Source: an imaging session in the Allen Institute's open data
# Running turns VIP cells on, and most familiar pictures turn them down, each by its own amount

VIP interneurons in visual cortex are best known for reporting that a mouse is running or that an expected stimulus has failed to appear. In the mouse described here, they also reported which picture was on the screen, largely through how far their activity fell. While she ran in front of a grey screen, their calcium signal stood 34% above its resting level. One familiar picture, flashed repeatedly, left it at 33%. Another cut it to 11%. Each level lasted through the gaps between flashes, and cells in separate visual areas largely agreed on which picture was which.

Much of the session follows from this balance between a drive that comes with running and a suppression that comes with pictures. A missing flash added a further rise, of much the same size whichever picture was showing. The cells imaged in the anteromedial area departed from the pattern. They responded little when a picture was missing, but gave a brief response when the picture changed.

## The circuit and the experiment

VIP cells, named for the vasoactive intestinal peptide they make, are inhibitory neurons that mainly inhibit other inhibitory neurons. Their chief targets are somatostatin (SST) cells, which inhibit pyramidal cells and also inhibit VIP cells in return (Pfeffer et al., 2013). Active VIP cells can therefore lift inhibition from pyramidal cells. Running excites them, partly through acetylcholine (Fu et al., 2014), whereas high-contrast gratings suppress them (Millman et al., 2020). Novel pictures excite them and familiar pictures suppress them (Garrett et al., 2020).

This Allen Institute session followed 80 VIP cells in a six-month-old female mouse, using the calcium indicator GCaMP6f imaged about 11 times a second. There were 20 cells in primary visual cortex (V1), 18 in the lateral area (LM), 20 in the anterolateral area (AL) and 22 in the anteromedial area (AM). All four areas were recorded together, each at a shallow depth (128–175 µm) and a deeper one (230–275 µm).

The mouse had been trained to lick for water when a picture changed, and knew the eight natural pictures from 26 earlier sessions. This was her first passive session with them, with the lick spout withdrawn and no rewards on offer. For an hour, a picture appeared for a quarter of a second every three quarters of a second. It repeated for typically 9 seconds before another took its place. There were 357 such changes, and 184 flashes were left out. Five minutes of grey screen came before and after, and a film ended the session.

She ran for 60% of the picture hour, at about 17 cm/s, and sat still for most of the remainder, so the same pictures can be compared in both states. Activity below means fluorescence as a percentage above each cell's level at rest, and differences are in percentage points. It is an indirect, slowed measure of firing.

## Running recruits nearly every cell, two seconds late

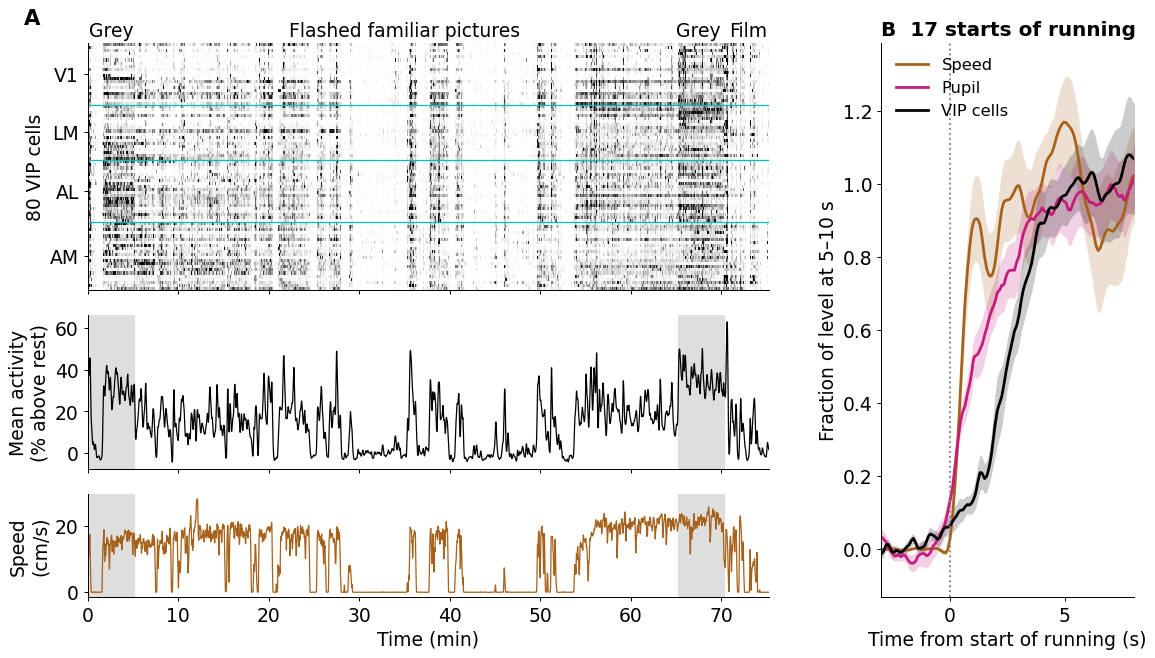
*A: all cells through the session (darker is more active), their mean, and running speed. B: the start of running. Shaded bands around curves in all figures are standard errors.*

Activity rose with running in 77 of the 80 cells, and no cell reliably fell. During the picture hour the running level averaged 20%, and activity inferred from discrete calcium transients was seven times that at rest. A single cell told running from rest with 72% accuracy, ten cells with 91% and all 80 with 98%.

The cells reported that the mouse was running much better than how fast. They averaged 12% at only 1–5 cm/s (7% if she had not just been running faster) and 21% at 15–20 cm/s. During sustained running, mostly at 16–21 cm/s, their correlation with speed was just 0.06. Arousal as seen in the pupil did not account for the effect. At matched pupil sizes, activity was 17% in running and 4% at rest, although only 43 seconds of rest had so wide a pupil.

The cells were surprisingly slow to join in. Across 17 starts, most of them during the pictures, speed reached half its eventual level in 0.5 seconds and the pupil within a second. VIP activity took 2.5 seconds (95% interval 2.0–3.1), and all four areas were similarly late. The indicator is unlikely to explain the whole delay, because the same cells could nearly double their signal within 0.8 seconds when a flash was omitted. Nor does the delay fit a movement artefact, since the brain shifted under the microscope within about 0.2 seconds.

A late, saturating rise that is alike in four areas suggests a shared modulatory input that accumulates. Acetylcholine is the obvious candidate from other work, but it was not measured here.

## Each picture sets its own level of activity

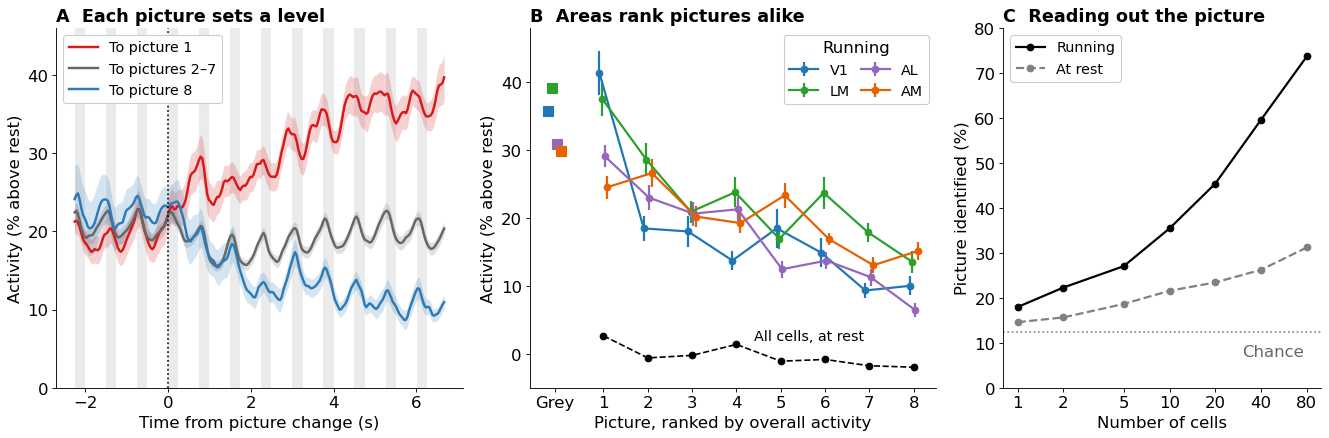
*A: mean activity around a picture change during running; grey bars are flashes. B: the level reached with each picture and with steady grey. C: identifying the picture from a single flash and the gap after it.*

During running, 72 of the 80 cells were less active with the pictures than with steady grey. How much less depended on the picture. Ranked from highest to lowest, the eight pictures held the population at 33, 24, 20, 19, 18, 17, 13 and 11%. Across 215 series of repeated flashes, picture identity explained 45% of the variance in population activity, and it significantly affected 69 of the 80 cells.

The cells largely agreed with each other. Of the 58 cells in V1, LM and AL, 40 were most active with the same picture, and virtually all were more active with the top-ranked picture than with the bottom-ranked one. The eight levels correlated at 0.78–0.91 between these three areas, and at 0.64–0.72 between them and AM. They were also stable, correlating at 0.95 between the earlier and later parts of the hour. The top-ranked picture supplied much of the effect. Among the other seven, identity explained 25% of the variance, and correlations between areas ranged from 0.5 to 0.9.

A new level took several flashes to form. About a third of the new picture's effect was present on its first flash, 60% on its third, and all of it by the sixth, some four seconds in. The slowness of calcium signals probably contributes to this. Each change also deepened the suppression briefly: averaged over all pictures, activity fell by 2.9 points during the second and third flashes, then recovered.

Behaviour did not explain the levels. Running speed and gaze did not differ significantly between pictures. The pupil differed by up to 6%, but the picture effect remained whole after allowing for pupil, speed, gaze, brain motion and time in the session. The surrounding tissue showed the same pattern at less than a tenth of the size. At rest the pattern was similar (correlation 0.85), but the levels spanned only 5 points instead of 21.

A likely mechanism is inhibition from SST cells, which familiar pictures excite in this task (Najafi et al., 2025). A picture that recruits them strongly would hold VIP cells low, and a newly changed picture, to which the cortex has not yet adapted, would do so more. At rest there is little activity to remove. Why one picture spared the cells is unknown. The pictures were matched in mean brightness, so weaker local contrast is a reasonable guess. That picture may also supply some excitation, because in V1 it lifted activity to 41%, above the 36% seen on grey.

## The population identifies the picture, mainly during running

From one flash and its following gap, the 80 cells identified which of the eight pictures was showing 74% of the time during running, against 12.5% by chance. This applies from the fourth flash of a series onward, in stretches of the session not used to learn the code. One cell gave 18%, ten gave 35% and forty gave 60%, with no sign of a ceiling. At rest, all 80 managed only 31%.

The shared level was not the whole code. The population mean alone gave 26%, and only about half of the repeatable variation with picture was common to all cells. The remainder lay in differences between cells and areas. The last quarter-second of the grey gap still gave 70%, so the signal cannot be screen light leaking into the microscope. The surrounding tissue, presumably the branches of VIP cells, gave 56%, but subtracting it fully left the cells' accuracy unchanged.

This code is slow. Most of it lay in sustained fluorescence, and discrete calcium transients alone gave only 27%. It describes what has been on the screen for the last few seconds, and it may arise because each VIP cell pools a somewhat different set of picture-driven neighbours. If VIP output follows the calcium signal, the disinhibition that running provides is adjusted to the scene being viewed.

## A missing flash adds a similar rise, whatever the picture

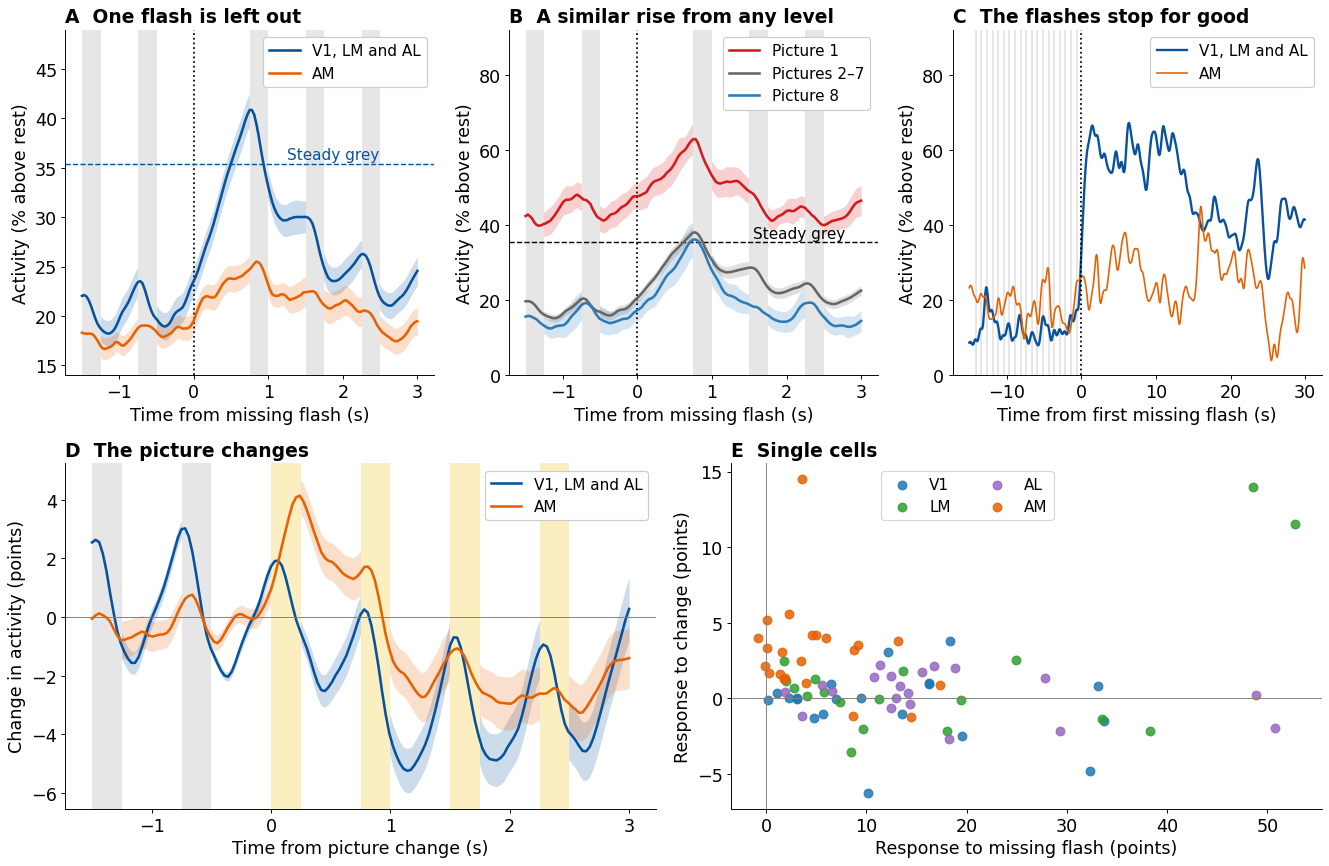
*All panels are from running. A: omitted flashes. B: the same in V1, LM and AL, split by the rank of the picture being shown. C: the end of the picture hour, a single event. D: picture changes, with the new picture in yellow. E: each cell's two responses, measured against ordinary repeated flashes.*

In V1, LM and AL, 51 of 58 cells climbed during each grey gap and fell after the picture appeared, a swing of about 4 points. When a flash was omitted, the climb continued until the next picture cut it off. This is the known behaviour of VIP cells with familiar pictures (Garrett et al., 2020). Here 54 of the 58 responded to omissions during running, by 15 points on average. At rest 40 did, by 4.5 points.

The climb began before the flash was due, and steepened from 13 to 21 points per second around that time. It carried the cells from 20% to a peak of about 40%. That is near the 35% they held on steady grey, but they were not simply returning to their grey level. The response was 12–19 points for all eight pictures, with no reliable difference between them. With the top-ranked picture, which did not lower their average activity, 11 omissions took them from 44% to a peak of 63%. Likewise, the 14 cells that lost least to the pictures gained as much from an omission as the other 44 (16 against 15 points).

The end of the picture hour was in effect an omission that never ended, and it too overshot. With the mouse running at a steady 21–22 cm/s, these cells jumped from 17% in the last minute of pictures to 59% in the first ten seconds of grey. They then settled to 35% over the final four minutes, still twice their earlier level. The start of the hour had produced the reverse step, from 31% to 14%.

Because each flash interrupts the climb, release from inhibition probably contributes. The overshoot calls for something more, such as a rebound or an excitation that builds during the gap. Neither requires a prediction of when the flash should come, and electrical recordings in the same task show cortical firing ramping straight through omissions (Nitzan and Buzsáki, 2025). With the rhythm of flashes fixed, however, this session cannot separate them from expectation.

The rise itself said little about which picture was missing. The activity pattern late in an omission identified the picture 39% of the time, perhaps helped by calcium lingering from earlier flashes. The increase alone gave 13%, which is chance, or roughly 20–25% with a code learned from the omissions themselves. This partly reconciles the picture code with reports that VIP omission activity carries no picture identity (discussed by Najafi et al., 2025). A largely nonspecific rise sits on top of a picture-specific level.

## Cells in AM respond to change and little to absence

AM cells were recruited by running as strongly as the others, but they treated the pictures differently. Only 8 of 22 responded to omissions. The average response was 4 points, against 13–18 in the other areas, and it came mostly from the shallow cells (7 points, against 2 in the deep ones). When the picture hour began, AM cells did not drop with the rest, going from 24% to 29%, although over the whole hour they too were less active than on grey (20% against 30%).

AM cells also gave a short response to a picture change, peaking about 0.3 seconds after the new picture appeared. It averaged 3.2 points and was significant in 10 of 22 cells. In the other three areas the average was under half a point and only 5 of 58 cells were excited, although two LM cells responded strongly. The AM response was the same size at both depths. The mouse slowed by about 1 cm/s at a change, but the response remained on changes during which her speed held steady.

This response depended on state, being undetectable at rest (0.3 points). It may also have weakened with time. During running it averaged 4.8 points in the first 25 minutes and 1.3 afterwards, but the decline was uneven, and the last long run still gave 2–3 points.

One guess is that VIP cells in AM receive more excitation from neurons that signal change, and less picture-driven inhibition. Any fading could reflect habituation to changes that no longer brought water. A duller explanation of the difference is that the AM field viewed a different part of the screen. Its cells were visually sensitive, since 15 of 22 distinguished the pictures, but one imaging site cannot establish a property of the whole area.

## Shallow cells lose more to the pictures

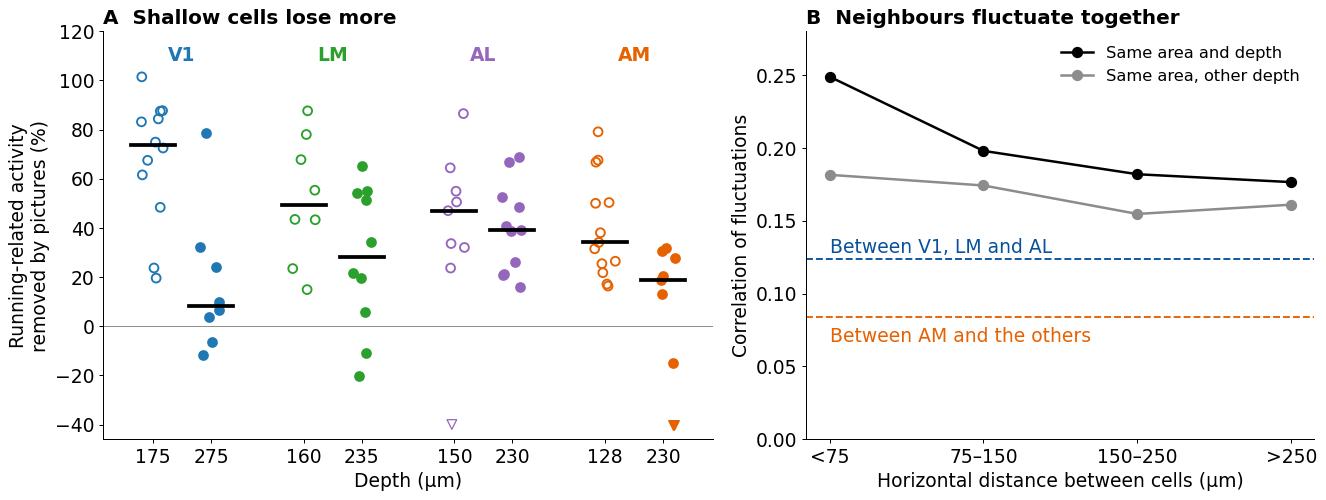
*A: the share of each cell's running activity on grey that is lost during the pictures. Bars are medians and triangles are off-scale cells. B: correlations between cells during running, after allowing for picture and behaviour.*

The pictures removed a median 50% of running-related activity from the 42 shallow cells, but only 23% from the 38 deeper ones. The direction was the same in all four areas, and held when each grey period was compared with the neighbouring ten minutes of pictures. The contrast was sharpest in V1, with 74% lost at 175 µm and 8% at 275 µm. It was also clear in AM, but uncertain in LM and slight in AL.

Deep V1 cells were not ignoring the pictures. They fell with each flash and recovered substantially in each gap, where their ordinary swing was nearly half the size of their omission response. In shallow V1 cells that fraction was about a sixth, so they stayed low through ordinary gaps and rose far only in the longer pause of an omission. Both groups responded well to omissions, by 14 points in shallow cells and 10 in deep ones.

Shallow VIP cells may receive longer-lasting inhibition, or the two depths may sample different VIP subtypes. Which layers lose VIP output as a result depends on where these cells send their axons, which was not traced.

## Neighbours share fluctuations beyond the common drive

Even with picture, speed, pupil and gaze accounted for, VIP cells rose and fell together from one flash to the next. Cells at the same depth and within 75 µm of each other correlated at 0.25, and those more than 250 µm apart at 0.18. Cells at different depths in one area correlated at 0.17. The figure dropped to 0.12 between V1, LM and AL, and to 0.08 between AM and the others.

The same ordering appeared on the grey screen, with 0.22 for near neighbours, 0.14 for distant cells at the same depth and 0.09 across areas. It therefore does not need pictures to create it. The surrounding tissue shared the local fluctuations, so stray fluorescence may inflate the values within an area, but it is an unlikely source of the coupling between areas.

VIP cells thus appear to combine a broadcast input with a weaker one belonging to their own area, perhaps from the local pyramidal and SST cells that they sample in common. AM was again the most separate of the four.

## What this mouse adds

In this animal, running determined how much VIP activity was available, the picture determined how much of it remained, and a pause in the pictures added a rise on top of whatever level had been set. The proportions varied with depth and area. These are observations from one session, with 8 to 13 cells at each site. Grey came only before and after the pictures, and resting fluorescence drifted down by a median 13%, so comparisons with grey are less secure than those between pictures.

Neither SST nor pyramidal cells were recorded, and more VIP activity need not mean less inhibition, because SST cells can also become more active when a mouse runs during visual stimulation (Pakan et al., 2016). The proposed mechanism makes a clear prediction: SST cells in the same locations should rank these eight pictures in roughly the opposite order.

